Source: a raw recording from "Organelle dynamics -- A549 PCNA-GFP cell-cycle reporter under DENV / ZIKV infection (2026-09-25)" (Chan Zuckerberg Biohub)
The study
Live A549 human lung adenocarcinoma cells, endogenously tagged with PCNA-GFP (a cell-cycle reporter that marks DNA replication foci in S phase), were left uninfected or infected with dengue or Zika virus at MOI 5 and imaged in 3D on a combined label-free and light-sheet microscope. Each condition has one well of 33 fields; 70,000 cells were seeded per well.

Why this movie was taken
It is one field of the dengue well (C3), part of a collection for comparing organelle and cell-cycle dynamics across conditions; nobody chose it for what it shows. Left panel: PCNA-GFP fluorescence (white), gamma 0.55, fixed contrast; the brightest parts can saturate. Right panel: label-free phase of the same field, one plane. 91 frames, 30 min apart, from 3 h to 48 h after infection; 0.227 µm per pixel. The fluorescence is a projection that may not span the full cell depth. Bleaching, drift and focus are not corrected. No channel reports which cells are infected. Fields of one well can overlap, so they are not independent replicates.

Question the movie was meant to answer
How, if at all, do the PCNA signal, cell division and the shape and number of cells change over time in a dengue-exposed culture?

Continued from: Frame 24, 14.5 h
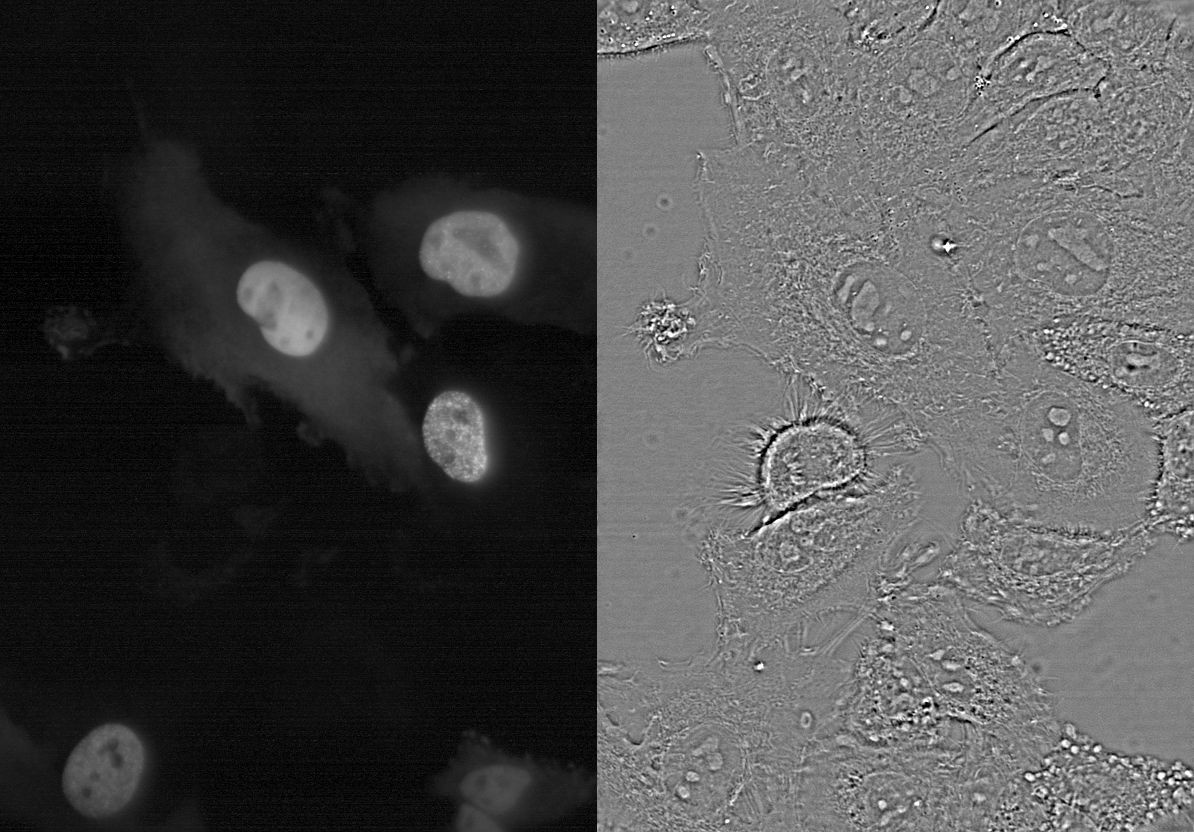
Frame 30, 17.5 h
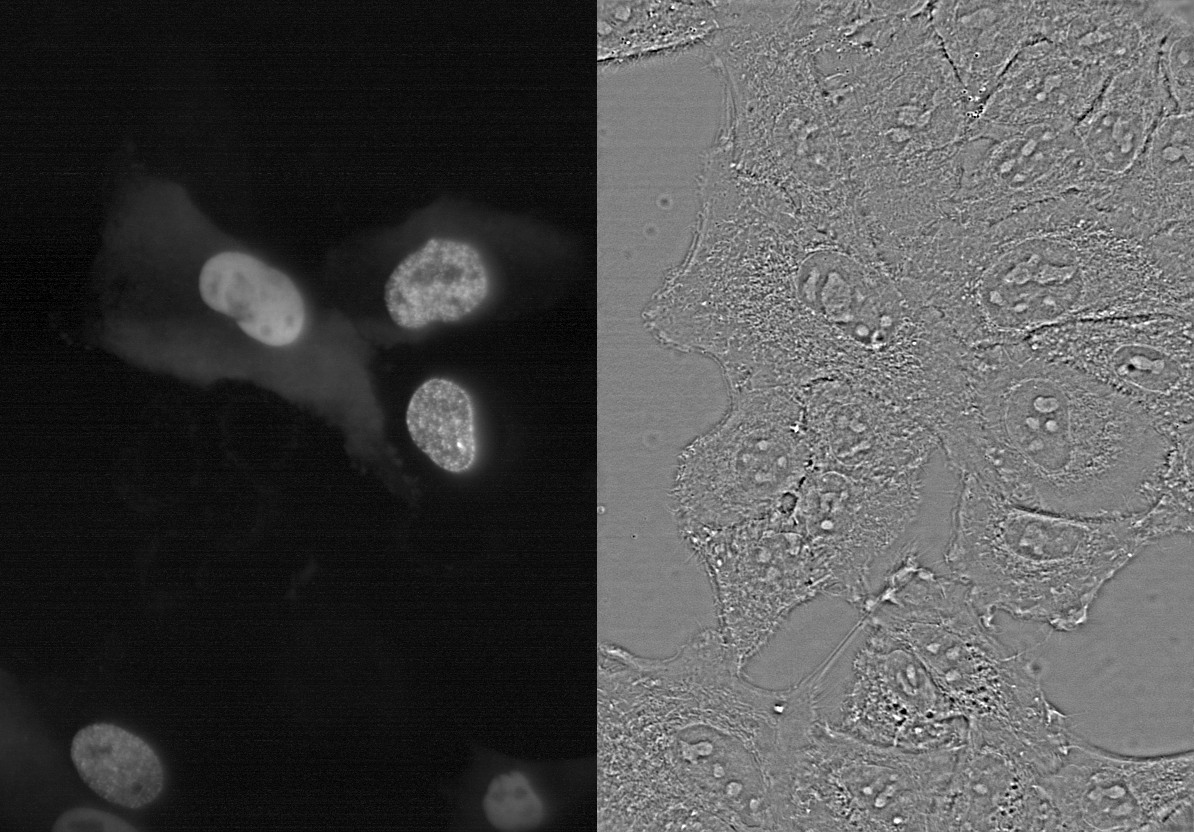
The right daughter enters S phase while its sister stays in G1. The granularity at 14.5 h becomes clear replication foci by 15 h, about 6 h after division, and they persist. The left daughter's PCNA remains smooth at 17.5 h, so sisters sharing one history can differ in G1 length by at least 2.5 h; infection need not explain this.

The middle cell is still replicating after about 9 h, its foci coarser, with one or two especially bright near the rim from 16.5 h, suggesting mid S moving later. The lower-left nucleus is clearly speckled at 17.5 h, so its earlier loss of contrast was probably focus, not the end of replication.

Both cells of the apposed pair divide. The rounded one has flattened by 15 h, its neighbour shows two separated chromosome plates at 15.5 h, and four nuclei now lie there; the earlier rounding was therefore mitosis. The left daughter's tethered body is gone by 16 h, probably resorbed, and a pointed lamella spreads from that edge.

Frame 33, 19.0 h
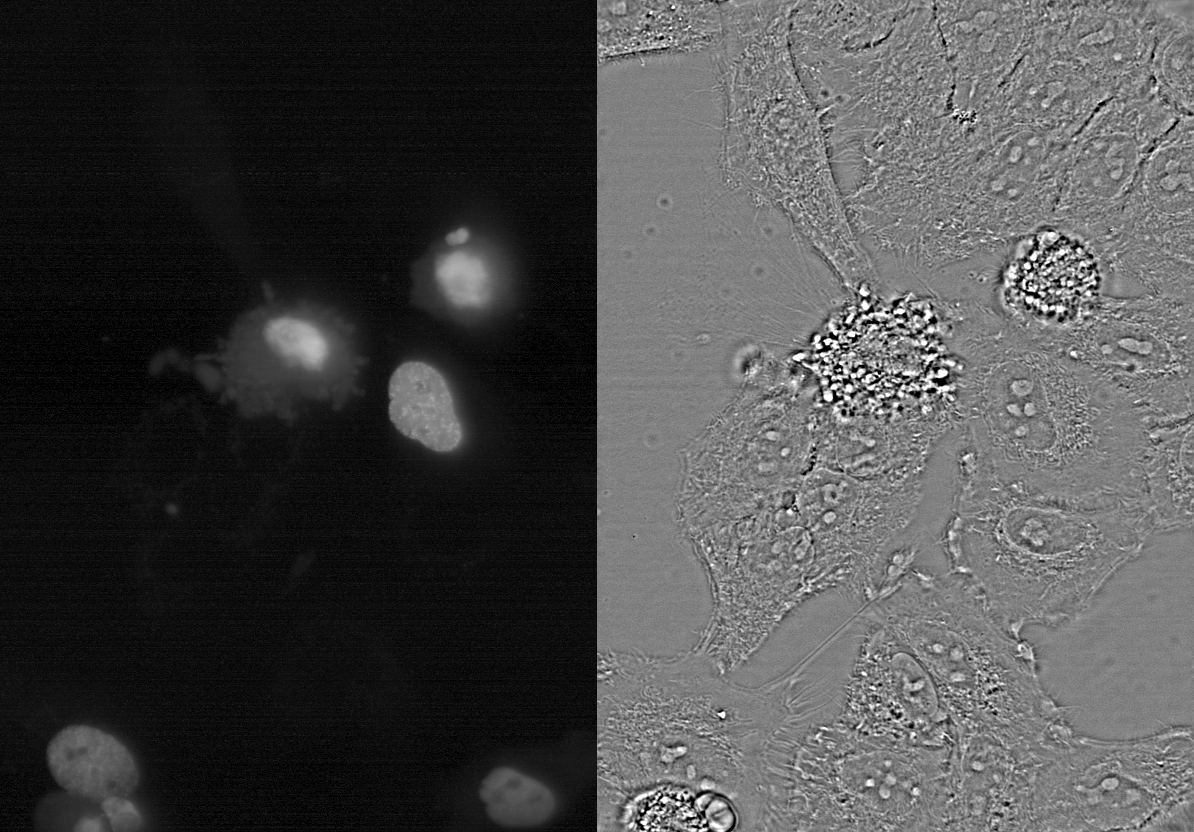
Both sisters of the 9 h division die within about 30 min of each other, by what looks like apoptosis. The right one, with S-phase foci still present at 18 h, collapses by 18.5 h into a shrunken, violently blebbing cell; by 19 h small PCNA-bright bodies lie apart from its condensed nucleus, probably fragments. The left one, still in G1 with smooth PCNA at 18.5 h, collapses the same way by 19 h. PCNA stays concentrated in the shrunken nuclei instead of flooding the cell, which argues against mitosis. A third PCNA-positive cell at the lower edge had collapsed by 18 h and bears swollen blisters by 19 h. Death in different cycle phases could reflect a state the sisters inherited, but the third cell died at about the same time. Dengue could be the trigger. PCNA-bright cells in two uninfected fields imaged the same way went on cycling and dividing to 48 h, so the tag and the light alone are unlikely causes.

A low-PCNA upper cell aligns its chromosomes at 18.5 h and has flattened by 19 h, so division continues. The middle cell's foci lose about half their contrast between 18 and 19 h, about 10 h into S phase.

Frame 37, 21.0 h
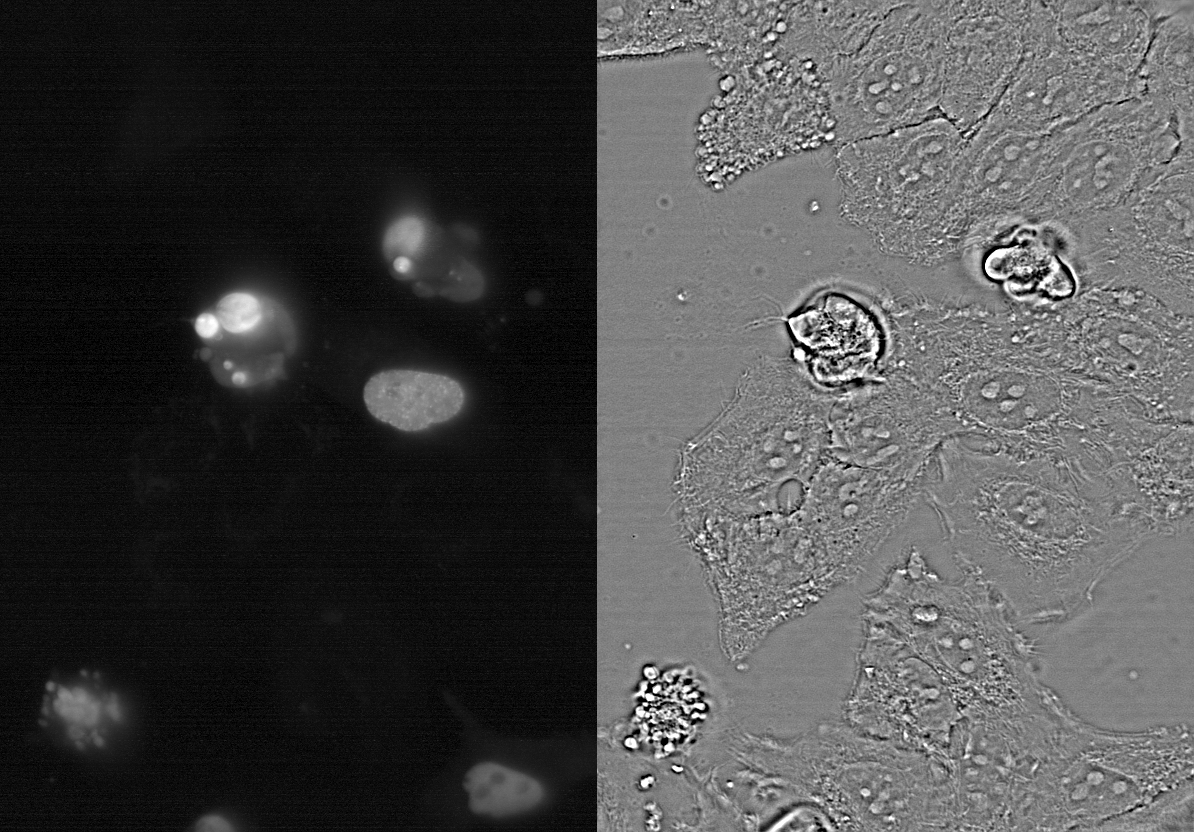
Apoptosis spreads to a fourth PCNA-bright cell, the lower-left one that began replicating at 8.5 h. Its nucleus is still intact at 19.5 h, but the cell rounds and the nucleus shrinks and becomes lobed by 20 h. It is blebbing by 20.5 h and a detached-looking cluster of PCNA-containing fragments by 21 h. Its possible sister, the middle cell, survives and still shows weak, scattered foci about 12.5 h after S-phase entry, so it is still replicating.

The two dead sisters move into late apoptosis: their nuclei become smooth, bright spheres, smaller PCNA-rich bodies accumulate, and fine blebs give way to large blisters. Retained PCNA suggests that the membranes have not yet fully ruptured. Deaths remain concentrated among visible PCNA expressers. Uninfected cells just as bright show no such wave, which fits an effect of dengue exposure, perhaps stronger in this subset of cells, but nothing here shows which cells carry virus.

A low-PCNA upper cell retracts into a teardrop, perhaps because its dying neighbour lost adhesion, then partly respreads with a blebbing margin and no visible division.

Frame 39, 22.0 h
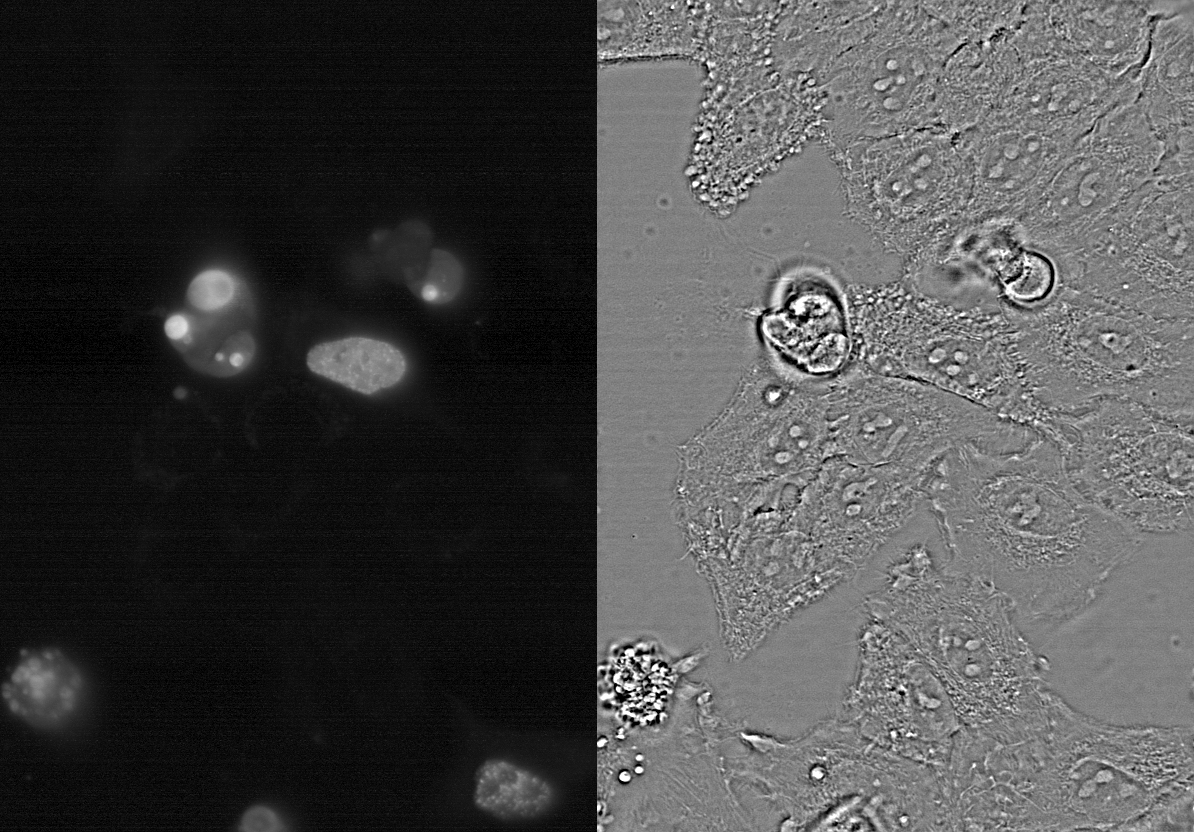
Another PCNA-bright cell, near the lower right, enters S phase: its nuclear PCNA is smooth around crisp nucleoli through 21.5 h, then breaks into dense foci by 22 h as clamps load at replication sites. This is the cell that appeared freshly divided at about 13.5 h, so its G1 lasted roughly 8.5 to 9 h, against 6 h in the right dead sister. Origin firing therefore continues in this culture despite four deaths among PCNA-bright cells.

The right dead sister's corpse shifts and loosens. Its large nuclear sphere dims and blurs through 22 h while phase shows that part of the corpse rising out of focus, so the dimming does not show that PCNA has leaked; one compact body stays sharp and bright. The left sister's nuclear sphere stays bright, so its membranes probably still retain protein.

The middle cell, still showing scattered replication foci, shifts toward the left corpse. Its nucleus is pinched at 21.5 h and tapered at 22 h, while its margin becomes studded with small blebs or vesicles. It may be squeezing into vacated space, or contracting under stress; its nucleus has not condensed, so this is not yet death.

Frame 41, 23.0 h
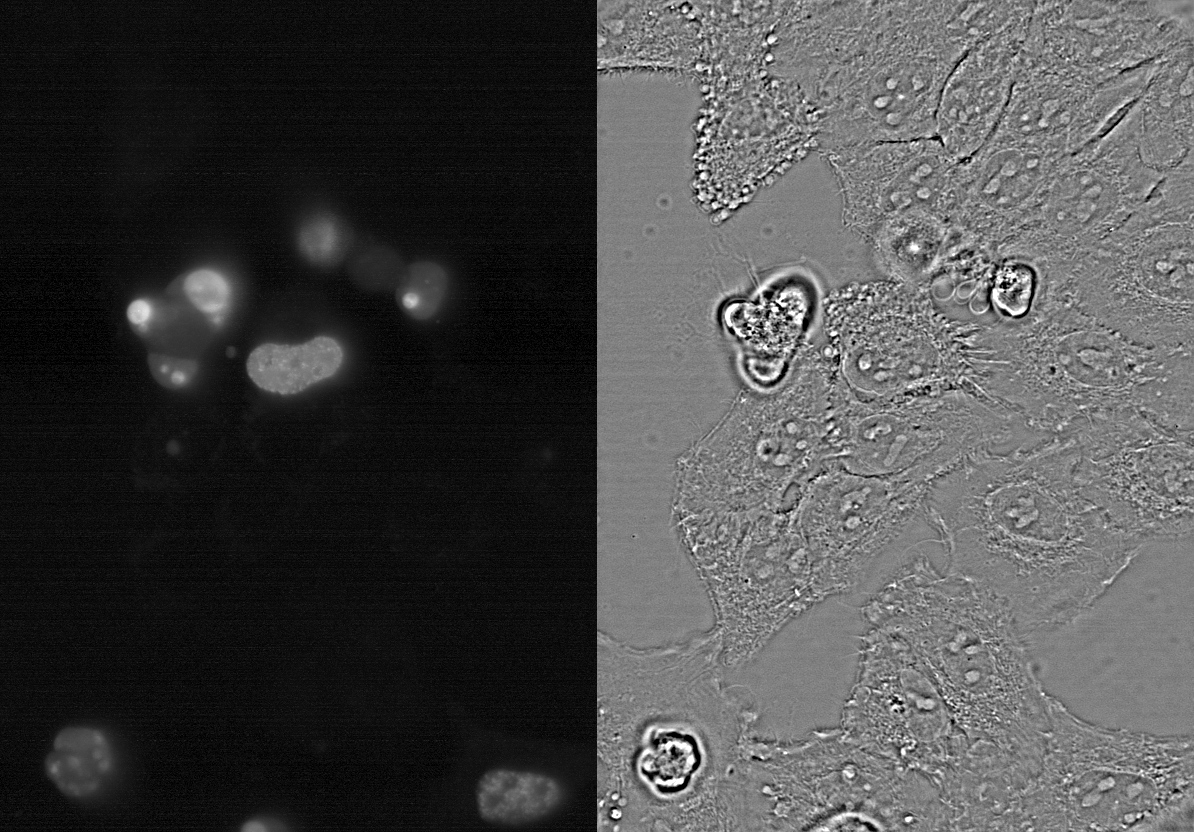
The middle cell migrates or contracts toward the left corpse and stays alive. By 22.5 h it has let go of its right-hand neighbours, leaving a fringe of retraction fibres on that side, and its nucleus changes from tapered to bean-shaped as the cell becomes more compact. Nuclear PCNA stays intact with weak scattered foci, about 14.5 h after S-phase entry. That is still within the 12 to 15.5 h that S phase lasts in uninfected PCNA-bright cells, so replication is not yet clearly prolonged. The vesicle-studded margin persists, so stress remains possible.

The lower-left corpse goes from a cluster of many small blebs to a few large, swollen lobes, as the dead sisters did earlier. Its PCNA dims and evens out, and a neighbour's thin sheet advances into the ground it left.

The right corpse's PCNA-positive sphere comes back into focus and brightens by 23 h, at the end of a chain of clear blisters, so it has kept its protein.

The lower-right cell keeps its dense S-phase foci.

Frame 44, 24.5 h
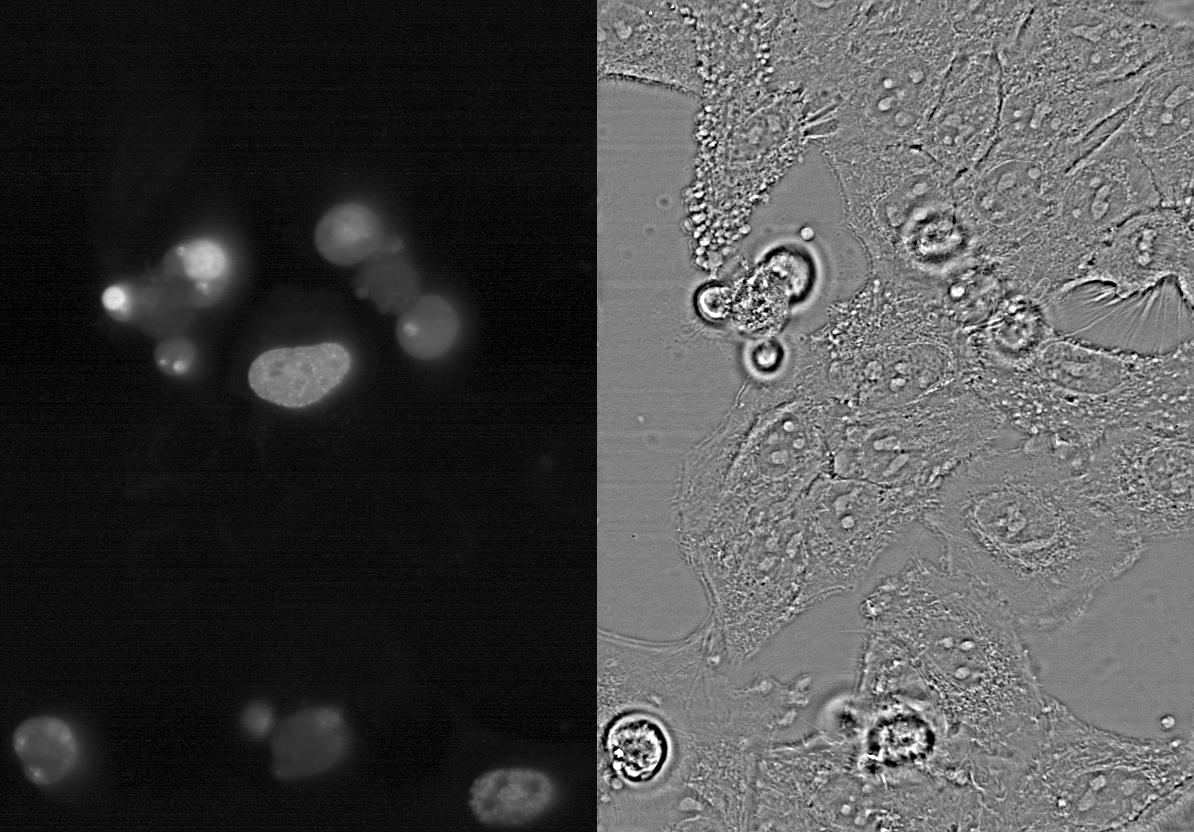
The middle cell recovers its spread form. Its nucleus goes from pinched bean to smooth oval by 24 h, and the cell flattens back against its right-hand neighbours where retraction fibres had stood, which favours reversible contraction over early death. PCNA foci still dot its nucleus and rim 16 h after S-phase entry, slightly beyond the 12 to 15.5 h seen in uninfected PCNA-bright cells, so replication is becoming slow.

The dead sisters keep swelling. In the right one, two lobes round into large spheres filled with even PCNA, one around a brighter core that is probably its nucleus, suggesting water entry while membranes still retain protein. The left corpse's lower lobe rounds up as a nearly separate body. Another PCNA-positive corpse, probably the third death, shifts in from the lower edge over living cells, so it is poorly anchored.

An upper-right low-PCNA cell enters mitosis. Its chromatin is condensed into coarse threads at 24 h, and at 24.5 h the cell has pulled back from its neighbour across retraction fibres, with a compact chromosome plate and spindle-like striations beside it. The lower-right cell remains in S phase.

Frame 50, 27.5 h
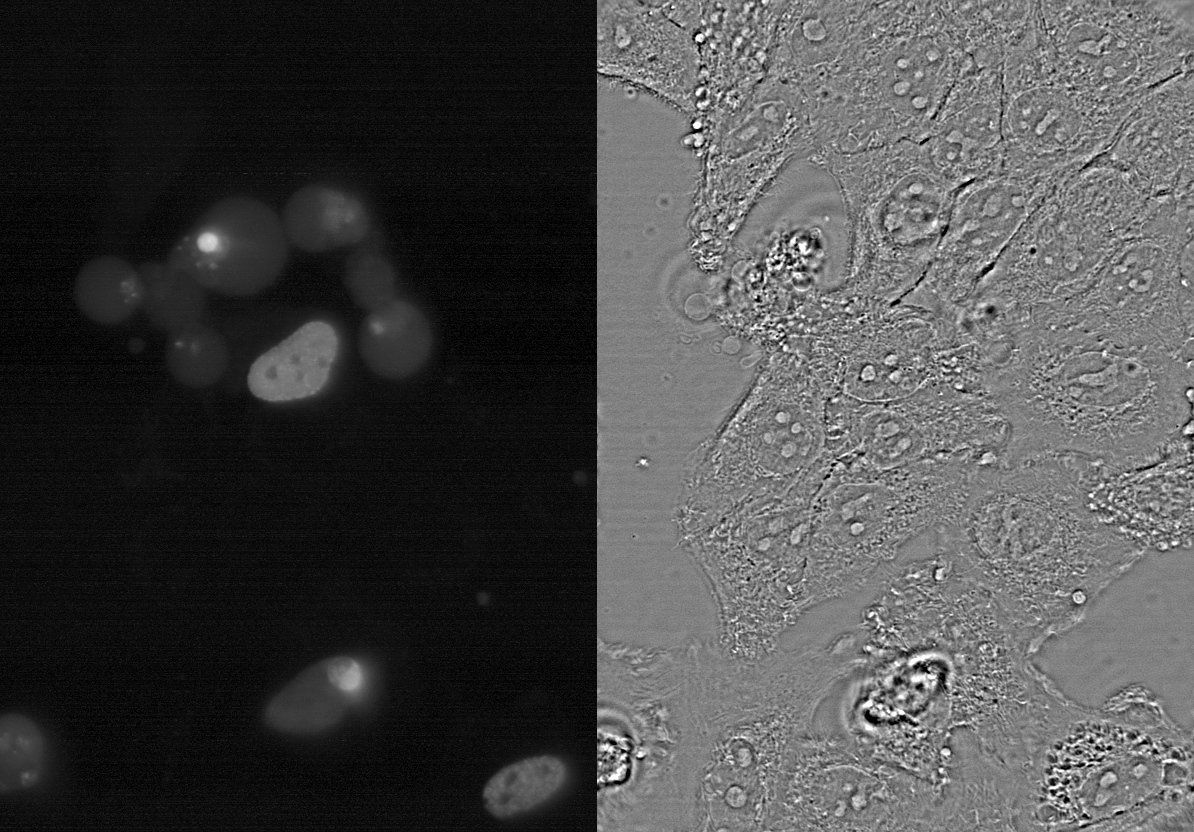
The middle cell has probably finished its long S phase and entered G2. Its PCNA foci thin to a few rim dots by 26.5 h, and by 27.5 h the nucleus is almost uniformly bright around sharp nucleoli. Replication therefore took roughly 18 to 19 h, against about 12 to 15.5 h in PCNA-bright cells of two uninfected fields, and it ended without the large, bright late foci those cells form.

The left corpse swells further, probably as its membranes lose control of ions and water. Its lobes expand into large, dim spheres and lose their strong phase contrast, as dilution or protein loss would produce, while one compact PCNA-bright nuclear remnant persists. The PCNA still filling the spheres argues against complete rupture. The loose corpse above the lower cells keeps changing shape and orientation.

The lower-right cell still has replication foci but becomes vesicle-packed and contracted by 27 h, an abrupt sign of stress; its nucleus has not condensed. The upper-right mitotic cell has flattened and rebuilt its nucleus by 25 h, closing the gap, so division continues. A low-PCNA cell at the right edge rounds, then spreads again with a granular margin; mitosis cannot be confirmed.

